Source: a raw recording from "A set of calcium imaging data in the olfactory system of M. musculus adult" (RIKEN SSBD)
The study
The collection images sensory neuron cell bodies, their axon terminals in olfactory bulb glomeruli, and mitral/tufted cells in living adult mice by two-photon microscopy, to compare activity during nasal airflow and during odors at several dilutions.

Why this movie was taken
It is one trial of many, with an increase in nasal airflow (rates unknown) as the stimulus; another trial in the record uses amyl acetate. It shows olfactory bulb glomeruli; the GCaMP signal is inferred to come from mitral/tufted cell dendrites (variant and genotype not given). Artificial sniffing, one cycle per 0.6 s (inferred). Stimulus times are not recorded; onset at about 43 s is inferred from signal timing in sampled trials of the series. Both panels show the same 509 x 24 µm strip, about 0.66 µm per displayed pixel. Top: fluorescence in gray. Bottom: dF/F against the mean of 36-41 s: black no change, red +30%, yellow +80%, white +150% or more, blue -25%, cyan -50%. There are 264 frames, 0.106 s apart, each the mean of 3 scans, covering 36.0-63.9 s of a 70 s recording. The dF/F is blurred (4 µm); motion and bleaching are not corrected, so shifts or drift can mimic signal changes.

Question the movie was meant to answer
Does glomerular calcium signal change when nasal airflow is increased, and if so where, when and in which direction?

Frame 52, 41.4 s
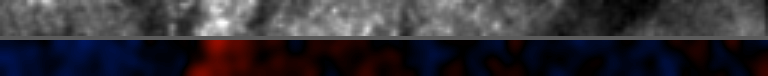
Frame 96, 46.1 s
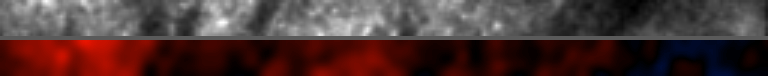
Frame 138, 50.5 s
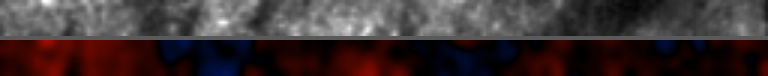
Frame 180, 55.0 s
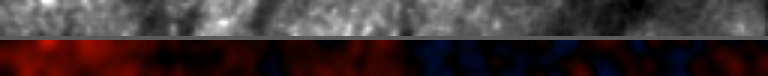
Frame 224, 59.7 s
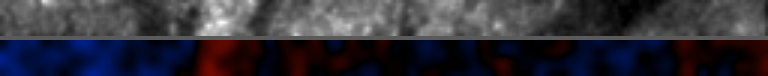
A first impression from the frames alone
Flow-period response splits into an adapting tonic level and a pulse that does not adapt. The movie shows a jump to about +41-44% that fades to a mean of about +9% by 51 s and then holds. The 0.6 s pulses stay larger than the roughly 5% baseline swing until 54.9 s, with troughs returning almost to baseline. Adapting mechanosensitive drive with an intact per-sniff response, or inhibition that builds up between sniffs, could turn a tonic signal into a phasic one. One glomerulus could then carry both flow change and sniff timing. The mechanism is inference.

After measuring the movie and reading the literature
Airflow response: sniff pulses fade with mean level
In one recording, raising nasal airflow brightened one part of a mouse's smell centre and enlarged its sniff-by-sniff pulses, but those pulses then shrank as the overall brightness fell, so the claim that the pulse does not adapt fails.

Repeated flow trials, sensory-terminal imaging, a calcium-independent marker and an inhibition block, all needed for the proposed mechanism, could not be run. What follows is one trial and one territory.

A step in nasal airflow activates the left glomerular territory. The first reader saw a mean that adapts and a sniff pulse that does not. The description is partly right; the pulse does adapt.

What is seen. Fluorescence jumps at about 43.3 s to a peak of 41% or 50% in the two parts measured. The mean decays with a time constant of 2-3 s to about 8%. The 0.6 s pulse exceeds the average baseline pulse in 18 of 18 flow cycles in both parts. The reader's 5% baseline swing is the half-swing; the full swing is about 10%.

The pulse falls from 20.5 to 15.0% in one part and 17.3 to 13.7% in the other. The decline is significant in 8 of 8 sub-blocks and in the gray panel as well. Synthetic constant pulses showed none. Frame averaging lowers the pulse by a constant 5%, movement at that rhythm is below 0.1 µm and saturation is negligible, so these do not explain it.

Why it looked like a split. The mean was measured from a baseline that probably already contains sniff-driven signal. Pooled over all periods, pulse size follows mean level (r = 0.97), and flow has no detectable effect once mean is known. From the extrapolated zero-pulse level, 22-26% below baseline, mean and pulse keep similar fractions: 0.67 and 0.73, 0.77 and 0.79. When flow ends the mean drops a further 14.5 points, so a tonic part had remained.

What went against this reading. The relation is not one exact line: its slope is about 1 before flow, 0.35 during, and weak and not significant after. Early pulses fall short of the line. After 49 s the mean drifts down while the pulse is flat. Other regions do not share the decline clearly: one of five declines and one rises. In one odor-driven area of the other movie the pulse falls much less than the mean. A phasic part that adapts less than the tonic part therefore stays possible, at about 15%.

The simplest account, at about 65%, is one sniff-locked signal that adapts, with compression at high level. Mechanical force, odor in the air and the site of adaptation are untested.

The likely source, Iwata et al. 2017, could not be read. The nearest paper opened already models mitral/tufted signals as one sniff response that habituates (PMC3610170). What remains is an airflow example, so the score is low.

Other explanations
1. Separate tonic and phasic parts, the phasic part adapting less (about 15%; a wholly non-adapting pulse, about 3%). For: relative to the pre-flow baseline L2 keeps 0.36 of its mean but 0.73 of its pulse size; pulse is flat after 49 s; slopes differ between periods. Against: pulse decline in 8 of 8 blocks, pulse size follows mean during flow, no separate flow term.

2. Indicator compression at high calcium (about 50% that it contributes; compatible with the best account). For: early cycles fall short of the line, and the slope is lower in flow than before it. It would hide part of the early pulse and so understate its adaptation. Not independently tested.

3. Inhibition building between sniffs (about 10%). For: troughs drop to near +1% and the mean is below baseline after flow. Against: peaks drop as well (L2 40 to 15%). Not tested by blockers.

4. Movement, focus, bleaching or display (about 3%). Against: movement <0.1 µm at 0.6 s, about 0.1% saturated pixels, abrupt onset and offset, region specificity. Slow bleaching could add to the post-flow undershoot.

5. Odor in the air stream instead of mechanical force. Cannot be excluded: no clean-air control.

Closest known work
Nearest paper opened: PMC3610170 (passages read). GCaMP imaging of mitral/tufted cells, modelled as one per-sniff response summed over sniffs; in awake mice the fit improved when the amplitude was allowed to decline with sniff number. Same: one sniff-locked response that habituates. Differs: odor, natural sniffing. Left as new: only that an airflow step in one territory shows the same kind of decline; no new principle.

PMC4672005 (passages read): mitral/tufted peak amplitude and rate change over successive odor sniffs, resembling a concentration drop. Differs: spikes, odor.

PMC3027679 (passages read): odorless nasal airflow gives respiration-related mitral/tufted firing in rats; slow field potential not changed by flow rate. Differs: electrophysiology, no mean-against-pulse decay in the passages read.

PMC7378796 (passages read): sniff-locked GCaMP signals at rest.

PMC12506969 (passages read): mice discriminate airflow; inhibitory neuron imaging.

PMC13116878 (passages read): baseline glomerular activity is partly airflow-driven, consistent with a baseline that contains sniff drive.

Not opened: Iwata et al. 2017 (likely source); PMC6596515 (Wu et al. 2017, airflow patterns; not in the open collection).

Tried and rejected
Could processing have made it? Each frame averages 3 scans, which lowers a 0.6 s sinusoid by a constant factor (0.95) and cannot create a decline. Onset trend: the fit removes a local slope, and constant synthetic pulses showed no decline. Dropping cycles before 46 s weakens but keeps the decline (L1 -0.22, L2 -0.43 %/s), so much of it lies in the first seconds. Colour decoding is approximate above 30%, but the gray panel, independent of the colour scale, gives the same decline. The excerpt ends at 63.9 s, so recovery of the undershoot is not seen, and the baseline is only 36-43 s.

Raw L2 max-minus-min also declines (18.4 to 14.3%).

Rejected: a single exact gain line, because slopes differ between periods. Rejected as support: D and R in the flow movie, whose mean falls steeply while the pulse stays near 3-5%; they resemble the claimed dissociation, but their pulse is barely above baseline and the areas are dim. G3's decline is not significant (-0.16, CI -0.37 to 0.02), and G2 rises.

